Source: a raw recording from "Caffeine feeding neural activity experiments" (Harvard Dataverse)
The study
Five starved, tethered adult female Drosophila were imaged in 4-min trials before, during and after drinking sucrose alone (one fly) or sucrose with 8 mg/ml (one fly) or 40 mg/ml caffeine (three flies). Trials of one fly are repeated measures.

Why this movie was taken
It is an unfed baseline, starting 7 min before this fly's feeding trial. The fly, starved 21-23 h, stands on an air-supported ball; all neurons express GCaMP6f and tdTomato. Top left: two-photon cross-section of the cervical connective (axons between brain and nerve cord), dorsal up (inferred), with the paired giant fibres at the dorsal midline; green GCaMP6f (calcium), magenta tdTomato (anatomy); not motion-corrected; 0.48 µm/px across. Top right: motion-corrected GCaMP dF/F, black 0 or less, blue 40%, red 100%, orange 200%, yellow 300%, white 400% or more; F0 comes from this trial's dim frames, and residual motion can mimic signal, mainly at edges. Bottom: synchronised side camera, head right, scale unknown. There are 243 frames, 0.986 s each (0-239.5 s), averaging 16 scans; moving legs or ball blur and steps are not resolved.

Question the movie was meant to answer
What does activity in the connective look like before feeding, when and where does it change, and how does it relate to the fly's visible behaviour?

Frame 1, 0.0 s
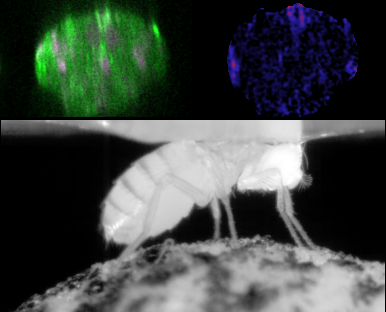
The cervical connective is the fly's neck cable: descending axons carry commands from the brain to leg, wing and abdominal circuits in the nerve cord, while ascending axons report body movement and state back to the brain. Spikes open voltage-gated calcium channels, so GCaMP6f brightens in active axons, although slowly enough that one 0.986 s frame sums many spikes. tdTomato does not sense calcium and marks where the axons lie. The trial asks how this traffic varies with behaviour in a hungry fly before any sugar or caffeine; starvation is known from other work to promote walking and food search.

At this moment the fly is standing quietly. Its visible legs are sharply resolved, with the feet planted on the ball and the proboscis apparently retracted, so little movement occurred during the exposure. The connective matches that rest: most of the cross-section sits near baseline dF/F, with only scattered low values that are probably noise. Small patches reach about 100% at the dorsal midline, near the giant fibres, and at both lateral margins. These may be axons with ongoing or residual calcium, but edge signals could also come from tissue shift, and no particular neuron can be named from position alone.

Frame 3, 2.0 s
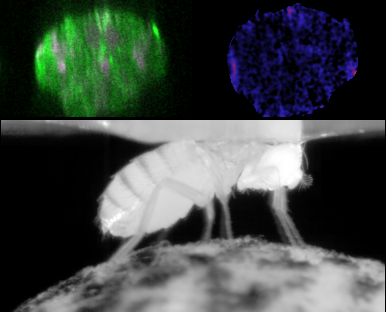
The fly leaves its still stance and begins a small postural shift. The visible legs blur by 1.0 s, and by 2.0 s the fore and hind feet sit further back, while the ball surface has also slipped slightly backward and the abdomen tip has risen and extended rearward. Stance legs pushing back on the ball would produce this, but it is too small to call walking, and individual steps could be hidden within each exposure. The proboscis stays retracted.

The connective shows no strong burst with this movement. The dorsal-midline patches from 0.0 s have largely faded to a small spot, so they were probably decaying calcium or tissue shift. The lateral margins stay near 100%. Across the interior, weak dF/F becomes more widespread by 2.0 s, though only slightly above its earlier scatter. It could be early recruitment of descending motor drive and ascending leg or abdominal feedback, but noise or residual motion remains possible.

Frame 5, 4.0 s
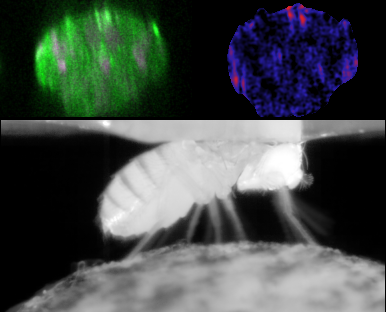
The small postural shift has become stepping, probably walking. At 3.0 s the fore and middle legs smear forward, and by 4.0 s several legs leave overlapping traces while the ball shows a different part of its surface. Repeated swing and stance would do this, though each exposure hides the step order. The proboscis still appears retracted, so this is locomotion without visible feeding.

Calcium now rises in restricted groups of axons. Paired dorsal-midline patches, faint at 3.0 s, exceed about 100% dF/F by 4.0 s, and raw GCaMP6f brightens there too, favouring real activity over edge shift alone. Both lateral margins gain smaller patches, and a few interior spots appear while most of the cross-section stays near baseline. The midline axons probably carry walking drive or leg-movement feedback. They lie near the giant fibres, but no escape jump is visible. Because GCaMP6f lags spiking, the later peak cannot distinguish command from feedback.

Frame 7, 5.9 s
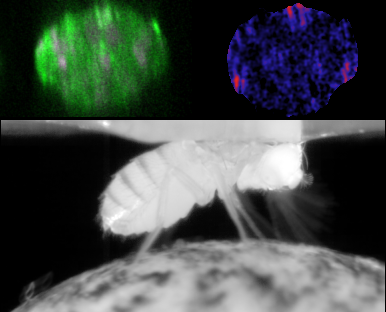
The fly probably walks forward briefly, then swaps whole-body stepping for foreleg movement on a steadier stance. At 4.9 s the legs and ball smear together, and a fibre on the ball is carried backward, as expected when stance legs push rearward. By 5.9 s the ball texture is sharp again and the visible hind and middle legs are resolved, yet the forelegs still sweep a wide fan beneath and ahead of the head. This may be the start of front-leg or head grooming, but searching or reaching could look the same at this exposure. No proboscis extension is visible.

Calcium stays confined to a few axon groups. The dorsal-midline pair persists near 100% dF/F but weakens slightly, while both ventrolateral margins remain active. A dorsolateral patch appears only at 4.9 s. The midline signal therefore outlasts the clearest ball movement, either because GCaMP6f decays slowly or because these axons also fire during foreleg movement. Residual tissue shift could contribute at the edges.

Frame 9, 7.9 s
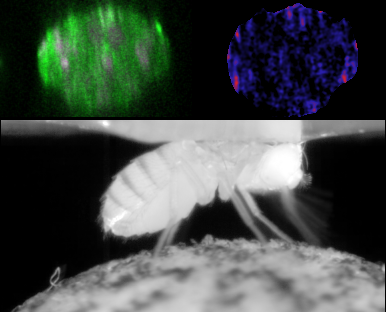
The fly settles into a braced stance while its forelegs keep sweeping below and ahead of the head, most likely front-leg rubbing, although reaching is still possible. Between 5.9 and 6.9 s the hind and middle feet reposition forward, and the fibre on the ball moves toward the head, opposite to its earlier travel. The stance legs therefore probably rolled the ball forward in a small backward adjustment. The ball then nearly stops and the supporting legs stay almost fixed, but the foreleg fan persists. The fibre's ghost image at 5.9 s shows that the ball was not yet fully still then, as I had implied.

The dorsal-midline axons remain near 100% dF/F at 6.9 s, then shrink to small spots by 7.9 s despite continued foreleg motion. This fits whole-body stepping or postural adjustment better than sustained foreleg drive. The ventrolateral patches persist and may relate to the foreleg movement, but the cross-section shifts slightly at 7.9 s, so the thin signals along its edge are unreliable.

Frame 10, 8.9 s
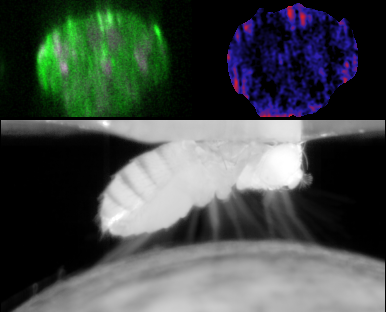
The fly breaks from its braced stance into vigorous whole-body stepping, most likely forward walking. The supporting legs that were sharp at 7.9 s now leave several faint traces each, the ball's texture is smeared throughout, and ghost images of its fibre trail rearward, as expected when stance legs push the surface back. The forelegs have probably joined the stepping, although some foreleg rubbing could be hidden in the blur. The proboscis stays retracted.

The paired dorsal-midline axons brighten again to about 100% dF/F, and raw GCaMP6f there is also stronger. They faded while only the forelegs moved and return with the other legs, which strengthens their link to walking over foreleg rubbing. Whether they carry walking drive or leg feedback remains open. Patches at the lateral margins are more numerous, but the connective has shifted ventrally and is cut off by the imaging field, so the new ventral strip is probably motion rather than calcium.

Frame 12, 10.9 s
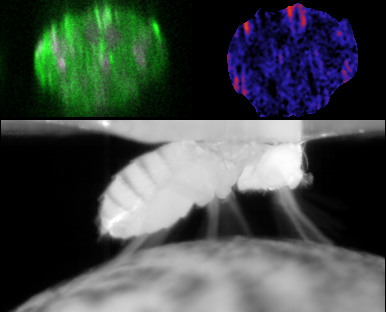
The fly keeps stepping but slows after its vigorous bout. The ball's texture is still streaked at 9.9 s, while by 10.9 s its blotches are recognisable and only slightly smeared. The legs form fewer, clearer traces, with the main foreleg traces reaching forward to the ball. Doubling and faint forward fans show that the legs are still moving, so the fly has not settled. The proboscis remains retracted.

Calcium does not fall with this slowing. The paired dorsal-midline axons strengthen slightly above 100% dF/F, so their signal does not simply track momentary ball speed. GCaMP6f may be summing spikes from the preceding steps, or these axons may signal a sustained walking state or leg load. A dorsolateral group on one side also stays strong through 9.9 and 10.9 s, with only a small spot opposite. GCaMP6f there is about 70% above its later resting level while tdTomato is only about 5% above, so calcium explains this patch better than an edge shift. Turning could produce such asymmetry, but it cannot be seen from the side. The ventral strip fades as the connective shifts back dorsally, supporting its reading as motion.

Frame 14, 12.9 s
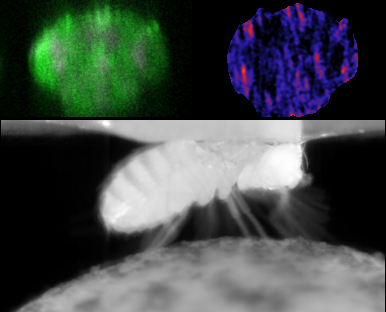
The slowing at 10.9 s was only a pause: the fly steps vigorously again, then shifts back toward foreleg movement. At 11.9 s the ball texture smears out completely, the legs dissolve into multiple traces, and the abdomen tip dips toward the ball. By 12.9 s the abdomen has lifted, the ball is much less smeared, and the middle and hind legs leave clearer, doubled traces. The forelegs again sweep a broad fan below and ahead of the head, probably rubbing, although the supporting legs are not fully still.

Traffic through the connective as a whole now reaches its highest level so far, with mean dF/F near 25%, as expected after several seconds of repeated leg movement. The dorsal-midline axons do not share this climb: they dip modestly at 11.9 s, just as the ball smears most. They therefore do not encode stepping vigour simply; they may signal starting to walk or changing posture. Their low raw brightness at 12.9 s is less telling, because tdTomato dims there too as the tissue moves. The dorsolateral group peaks at 11.9 s. New interior patches at 12.9 s are probably calcium, since GCaMP6f brightens by about 40% while tdTomato changes much less. The ventrolateral patch brightens partly in both channels, so motion contributes there. These interior axons could carry foreleg commands or feedback.

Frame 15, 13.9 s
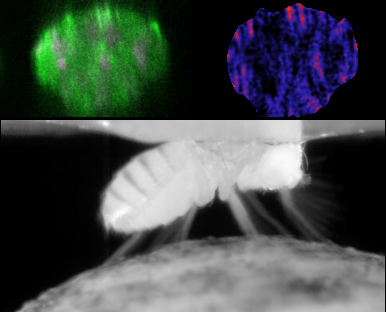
The fly steadies its body and takes up a wider stance, but its legs have not come to rest. The abdominal bands sharpen and one hind leg reaches further back, while the middle-leg traces gather into one thick, slightly blurred trace. The ball shows a different patch of surface, so it rolled in between. A foreleg trace now reaches the ball, and the fainter fan extends further ahead of the head. This could be forward reaching, swing steps or head grooming, which makes rubbing less certain than I suggested at 12.9 s.

The dorsal-midline axons recover to about 100% dF/F or slightly more as stepping eases. This again fits posture, leg load or a change of movement better than stepping speed, although sharper raw axon profiles may exaggerate the rise. One interior patch persists in this steadier image, making real calcium there more credible. The strongest ventrolateral patch shrinks, so tissue motion may have inflated it. A diffuse ventral patch near the edge remains uncertain.

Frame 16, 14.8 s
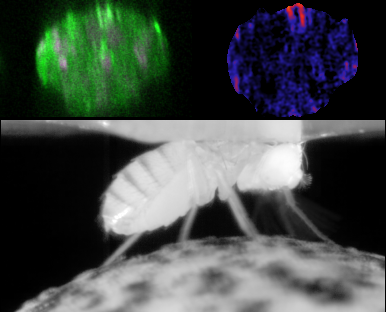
The fly comes to a near-standstill, with its body carried on planted legs. The ball's blotches are now crisp, and the hind and middle legs have each resolved into one trace. A foreleg reaches the ball as a distinct line, while only a faint fan remains beneath and ahead of the head, so brief or residual foreleg movement has not quite ended. The proboscis still appears retracted.

Most of the connective quietens with the body: the interior patch disappears, the dorsolateral signals shrink, and the ventral patch nearly fades. Interior GCaMP6f falls while tdTomato stays almost level, so falling movement-related traffic explains this loss better than an end to tissue motion. The dorsal-midline pair instead strengthens above 100% dF/F, peaking near 150% at its dorsal edge. GCaMP6f is raised by about 65% there with tdTomato nearly unchanged, so calcium really is high. These axons therefore probably signal stopping, posture or leg load, or lagging calcium from the last steps, rather than ongoing stepping drive.

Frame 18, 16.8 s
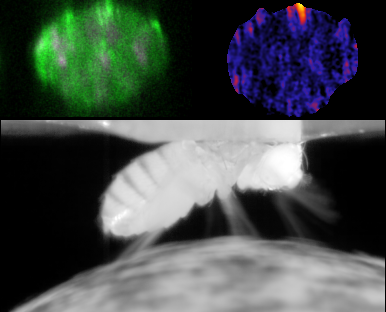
The fly's standstill lasts only about a second before it launches another vigorous bout of stepping. At 15.8 s the planted legs still leave clear traces, but faint extra ones appear around them and the ball's blotches wash out, so movement probably began partway through that exposure. By 16.8 s the ball is strongly streaked and the visible legs are blurred into faint traces. The forelegs also fan out ahead of the head, either in long swing steps or in reaching. The proboscis appears retracted.

The dorsal-midline axons dip slightly at 15.8 s, then one side climbs to about 300% dF/F, the strongest signal so far. Raw GCaMP6f at that site, once aligned, is about twice its later resting level while tdTomato is almost unchanged. The peak is therefore mostly calcium, even though the connective has shifted dorsally by about 2 µm. The partner axons on the other side stay near 150%, so the asymmetry is also probably real. This rise with renewed stepping weakens my 14.8 s preference for stopping or posture and fits walking onset or changes of movement better. Dorsolateral patches return weakly. The ventral strip seen only at 15.8 s is probably motion.

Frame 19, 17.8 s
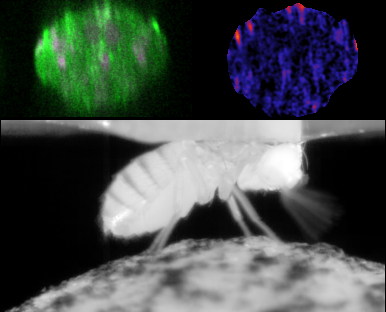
The fly stops stepping and braces on its middle and hind legs while its forelegs keep sweeping. The ball's blotches are now crisp and the supporting legs resolve into distinct, planted traces, but the forelegs still form a broad fan below and ahead of the head, with no clear contact on the ball. This is the braced pattern of 7.9 s again, so foreleg rubbing is most likely, although reaching remains possible. The proboscis still appears retracted.

The dorsal-midline signal falls from about 300% to 100-120% dF/F, and raw GCaMP6f dims there too. As at 7.9 s, these axons weaken when only the forelegs move, which argues against foreleg drive and fits stepping, its onset or whole-leg feedback better. Dorsolateral groups on one side instead strengthen to about 100-150%, with a small patch at the opposite margin. These could accompany foreleg movement. They lie near the edge, but GCaMP6f is raised there by about 65-75% against 11-16% for tdTomato, so most of the rise is probably calcium, with some contribution from residual motion.

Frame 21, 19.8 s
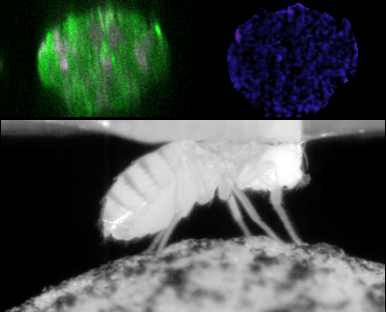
The fly ends its foreleg sweeping and comes to full rest on the supporting stance it already held. The ball and the middle and hind legs barely move throughout. At 18.8 s the foreleg fan is fainter and a steadier leg trace appears beneath the head; by 19.8 s the visible foreleg is sharp and planted on the ball, with no fan left. The proboscis stays retracted.

The connective quietens unevenly. The dorsal-midline axons fall to about 50% dF/F by 18.8 s, while the forelegs still move, and are near their resting level by 19.8 s, so most of their calcium clears within about 2-3 s of stepping ending. Staying low with the legs planted argues against the static posture or leg load I favoured at 14.8 s; lagging calcium from stepping explains that peak better. A lateral patch still reaches about 100% at 18.8 s and fades by 19.8 s, as foreleg commands or feedback would. GCaMP6f there is raised far more than tdTomato, so this is unlikely to be tissue motion alone.

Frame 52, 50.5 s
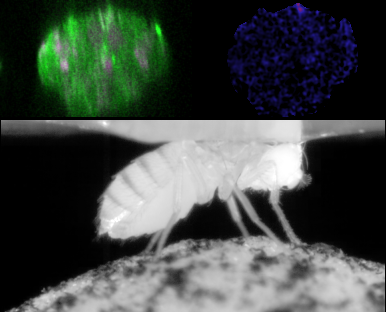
The fly rests for about 30 s, and traffic through its connective stays low. The ball keeps the same position and the legs stay planted with only slight foot or joint adjustments, so no net walking occurred. The abdomen extends slightly rearward, probably through a slow change in body-wall muscle tone. The proboscis appears retracted.

The lateral patches are gone within about 2 s of the forelegs stopping and do not return at comparable strength, supporting their link to movement. Because quiet frames probably set F0, low dF/F means minimal activity for this trial, not silent axons.

One group of axons breaks this quiet. At the extreme dorsal midline, on the side that peaked at 16.8 s, calcium jumps to roughly 90-110% dF/F at 33.6, 40.6 and 49.5 s. The first two jumps are over by the next frame, and the third fades through 50.5 s. GCaMP6f rises about 50-65% there with tdTomato almost unchanged, so these are real transients rather than tissue shift. A small dorsolateral spot on the other side can accompany them. The legs and ball do nothing visible at these moments, and the abdomen shows no consistent movement. The axons therefore need not signal stepping alone: unexecuted motor drive, alerting or a sensory input could fire them in brief bursts.

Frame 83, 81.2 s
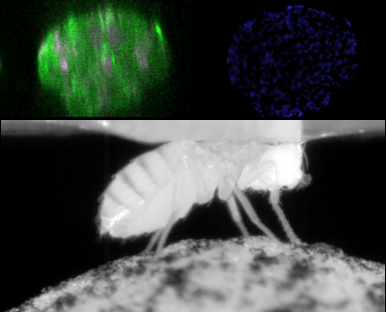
The fly stays at rest for another 30 s, and its connective settles into its quietest stretch so far. The ball keeps its position, the visible legs stay planted in the same stance, and the proboscis appears retracted, although a brief twitch could have been missed. Holding this stance still requires leg motor activity, but local nerve-cord circuits and low, steady firing could probably supply it without calcium rising above this trial's F0.

The weak dorsal-midline signal of 50.5 s is gone by 55.4 s and does not clearly return, so it was a brief flicker rather than a sustained resting signal. Elsewhere, low dF/F specks change place from frame to frame, as noise would, and thin traces along the ventral edge probably reflect slight tissue shift. Hunger alone is therefore not driving continuous walking or strong, sustained traffic in this fly. The quiet fits activity tied mainly to movement, but cannot separate commands from feedback.

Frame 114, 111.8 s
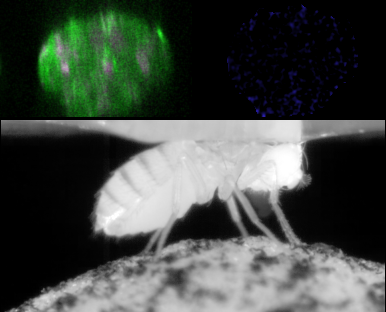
The fly stays standing but begins pumping its proboscis in and out, with no food in view. From 92.0 s it makes at least eight extensions, roughly one every 2-3 s. The early ones withdraw fully, at 94.0, 96.0 and 98.0 s, and the reach grows until the labella (the paired pads at the tip) show far below the head between 99 and 109 s. A pause follows at 110-111 s, then a shorter extension begins by 111.8 s. Spontaneous rhythmic extension fits this best; hunger could contribute. The legs and ball stay fixed, but the abdomen sags lower and further back as the bout starts and lifts again by 111.8 s. Moving haemolymph or a shared change in muscle tone could link the two.

Proboscis motor neurons sit in the brain's subesophageal zone [PMC5315463], so these movements need little descending traffic, and no strong burst appears. Each extension instead displaces the connective sideways by about 1 µm and widens its profile, so weak lateral bands seen only in extended frames may be deformation. A faint midline signal behaves differently: it builds over the first extensions, persists while the proboscis is withdrawn, and fades by about 112 s, with GCaMP6f up by about 20% relative to tdTomato. Known ascending neurons integrate proboscis extensions over more than 10 s [PMC10076225]; these axons could be of that kind, but cannot be identified here.

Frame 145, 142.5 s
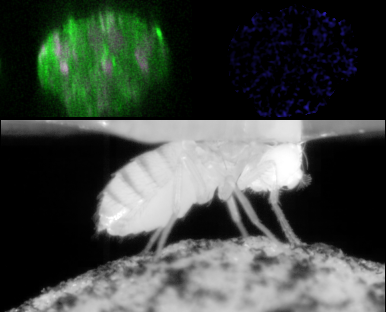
The fly winds down its bout of proboscis extensions and returns to quiet standing. Three further extensions, near 113, 116 and 119 s, each reach less far than the last, and by 120 s the proboscis is withdrawn and stays so. Such a graded run-down suggests that the drive from the proboscis circuit wanes rather than being switched off. The abdomen lifts and draws slightly forward over the same period, reversing its sag during the bout, so abdominal pressure or muscle tone probably changed along with the proboscis movements. The ball and legs stay fixed.

The connective shows no burst as the bout ends, consistent with proboscis control residing largely in the brain, and its sideways displacements subside with the extensions. At 136.6 s, about 17 s later, one side of the extreme dorsal midline jumps to about 90% dF/F, with a smaller dorsolateral spot on the other side; the signal is fading at 137.6 s and gone within another frame or two. GCaMP6f rises there while tdTomato does not, and no body part visibly moves. This is the same brief resting transient seen at 33.6-49.5 s, so these axons still fire spontaneously or on an unseen input.

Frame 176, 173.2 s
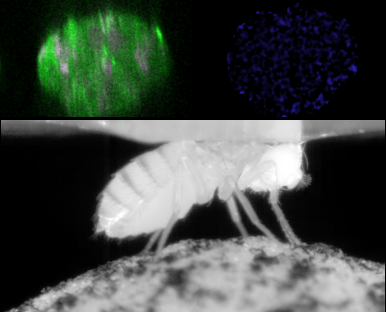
The fly keeps standing for another 30 s, and its connective stays at resting traffic apart from one brief transient. The supporting legs and ball hold their positions and the proboscis stays retracted, so no walking or grooming bout is visible and the extensions have not resumed. The abdomen makes small up-and-down movements, most clearly between about 153 and 158 s, probably from changing body-wall muscle tone or internal pressure.

The same one-sided dorsal-midline group fires again at 144.5-145.5 s, reaching about 85% dF/F over two frames, then is quiet by 146.5 s. GCaMP6f brightens there without tdTomato and without visible behaviour. The abdominal movements near 155 s bring no such signal, which argues against abdominal movement as its cause. Elsewhere, low dF/F waxes and wanes across the whole cross-section, almost vanishing at 147.5 s and returning by 152.4 s. Such diffuse changes fit imaging noise or slight focus drift better than a command in particular axons, although weak shared activity is possible. The small lateral spot at 173.2 s lies at the edge and cannot be tied to any movement.

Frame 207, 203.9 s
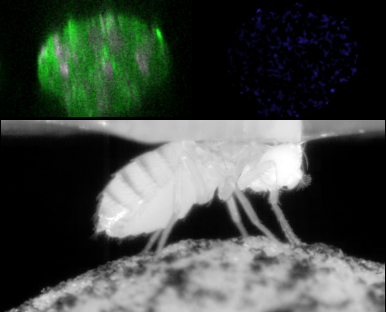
The fly goes on standing for another 30 s, and no axon group in its connective shows a sustained rise. The legs stay planted, the ball keeps its position and the proboscis appears retracted. The abdomen keeps making small adjustments, including a brief dip near 188-190 s, so body-wall muscles remain active during this stance.

The small lateral spot of 173.2 s is gone by 178.1 s, so it was a brief transient or edge noise. The one-sided dorsal-midline group gives only faint flickers, about 30% dF/F, near 180 and 196 s. Neither coincides with the abdominal dip, so these axons are not simply reporting abdominal movement. Diffuse low dF/F still fluctuates without matching behaviour, as noise would. A narrow dorsolateral profile stays bright in raw GCaMP6f yet near baseline in dF/F, so it probably has high expression or steady resting calcium rather than a new burst.

Three minutes without visible stepping show that this hungry fly can hold its stance with traffic close to the trial's minimum.

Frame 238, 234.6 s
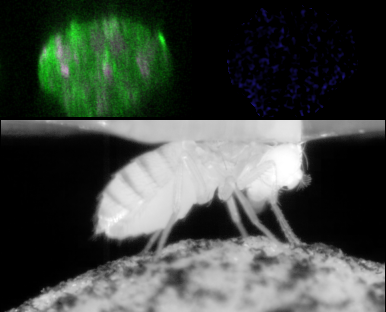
The fly keeps its legs planted but its proboscis becomes active again, this time mostly held rather than pumped. At 223.7 s it extends within one exposure, leaving a blurred tip beneath the head. From 224.7 to 233.6 s a rounded, sharply outlined tip with a bright highlight hangs there almost unchanged in size, so the fly holds the proboscis partly extended with the labella exposed. At 234.6 s a blurred, translucent edge reaches further down, a second brief extension from that posture. The steady outline attached to the mouthparts, and the extension from it, suit a proboscis better than a growing drop of regurgitated fluid.

The connective shows no burst with either extension, and its slight displacement at 234.6 s probably comes from head or proboscis muscles. Local brain circuits could drive this with little traffic through the neck. The one-sided dorsal-midline group does fire briefly, to about 60-70% dF/F, at 204.9 and 231.6 s. The first comes long before the mouth moves, and the second comes while the proboscis is held still, about 3 s before it extends further. These transients therefore do not track proboscis movement closely. Diffuse dF/F elsewhere varies as noise would.

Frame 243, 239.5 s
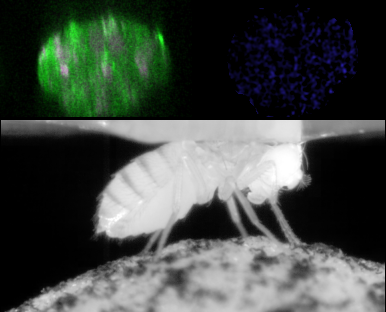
The fly ends the further extension of 234.6 s but does not put its proboscis away. By 235.5 s the blurred lower edge is gone, leaving a sharply outlined body with lobes and a notch beneath the head, which then stays nearly still to 239.5 s. It protrudes slightly more than before that extension. The lobed form is a partly extended proboscis with its labella showing, so the fly is again holding a posture, which needs steady activity in proboscis motor neurons. The legs and ball hold still.

The connective shows no matching response: diffuse dF/F rises and falls between successive frames while the mouthparts stay put, as noise would, and the dorsal-midline axons do not brighten. Holding the proboscis out therefore needs little traffic through the neck, as expected if brain circuits control it. The unfed baseline ends with the proboscis extended but the neck nearly quiet. Its strongest signals came with the early stepping bouts, though the direction of traffic remains unresolved.

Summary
The cervical connective carries descending commands from brain to nerve cord and ascending body reports back, and GCaMP6f rises where axons fire. The fly stood at 0.0 s, shifted posture by 2.0 s, then alternated probable walking with braced foreleg sweeping, probably rubbing, until about 19 s. Dorsal-midline axons rose near 100% dF/F with stepping at 4.0 and 8.9 s. They weakened during foreleg sweeping at 7.9 s, and one side peaked near 300% as stepping resumed at 16.8 s. They fell to about 50% by 18.8 s and near rest by 19.8 s, when a lateral patch also faded. Mean dF/F across the connective peaked near 25% at 12.9 s.

From 19.8 s the fly kept its legs planted for about 220 s with traffic near this trial's minimum. One-sided dorsal-midline transients of 1-2 s broke this quiet at 33.6, 40.6, 49.5, 136.6, 144.5, 204.9 and 231.6 s without visible limb movement. The fly pumped its proboscis about eleven times between 92 and 119 s, then held it partly extended from 224.7 s to the end, with further brief extension at 234.6 s. Neither produced a strong burst in the connective.

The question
The movie answers this partly. Before feeding, activity in this hungry fly was low at rest and rose during movement, chiefly at the dorsal midline and lateral margins. Frames at 4.0, 8.9 and 16.8 s show rises with stepping; those at 7.9 and 18.8 s show midline decline while only the forelegs moved. At the midline, GCaMP6f rose with little change in tdTomato, so these signals are mostly calcium; the ventral strips and part of the ventrolateral signal brightened in both channels and are motion. The relation to behaviour is loose: midline signal dipped modestly during fast stepping at 11.9 s and fired repeatedly at rest. Slow GCaMP6f and one-second frames leave timing and direction of traffic unresolved. One trial cannot show what hunger causes.

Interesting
1. One dorsal-midline axon group fired both at the largest walking-related peak (16.8 s) and in brief isolated transients at rest. It may signal movement transitions, motor readiness or an alerting input rather than speed. Confidence is moderate that the transients are calcium, low for their meaning. Imaging genetically identified axons faster, then activating or silencing them, would test this.

2. The proboscis extended rhythmically while the legs stayed planted. A faint midline signal built up during the bout and persisted between extensions, as ascending neurons that integrate proboscis extensions would [PMC10076225]. Confidence is high for the extensions, low for the axons' identity, because extension also deforms the connective. Imaging those ascending neurons with deformation correction would test it; comparing fed and starved flies would test hunger.

3. All visible stepping fell in the first 18 s, before a long standstill. Trial onset, perhaps laser or light, might have aroused the fly, but in a baseline of the same fly 13 min earlier the ball stayed still for about 11 s and moved again near 138 and 160-167 s, so chance is at least as likely. Confidence is low. Recording behaviour before scanning, and varying or shamming laser onset across flies, would test this.

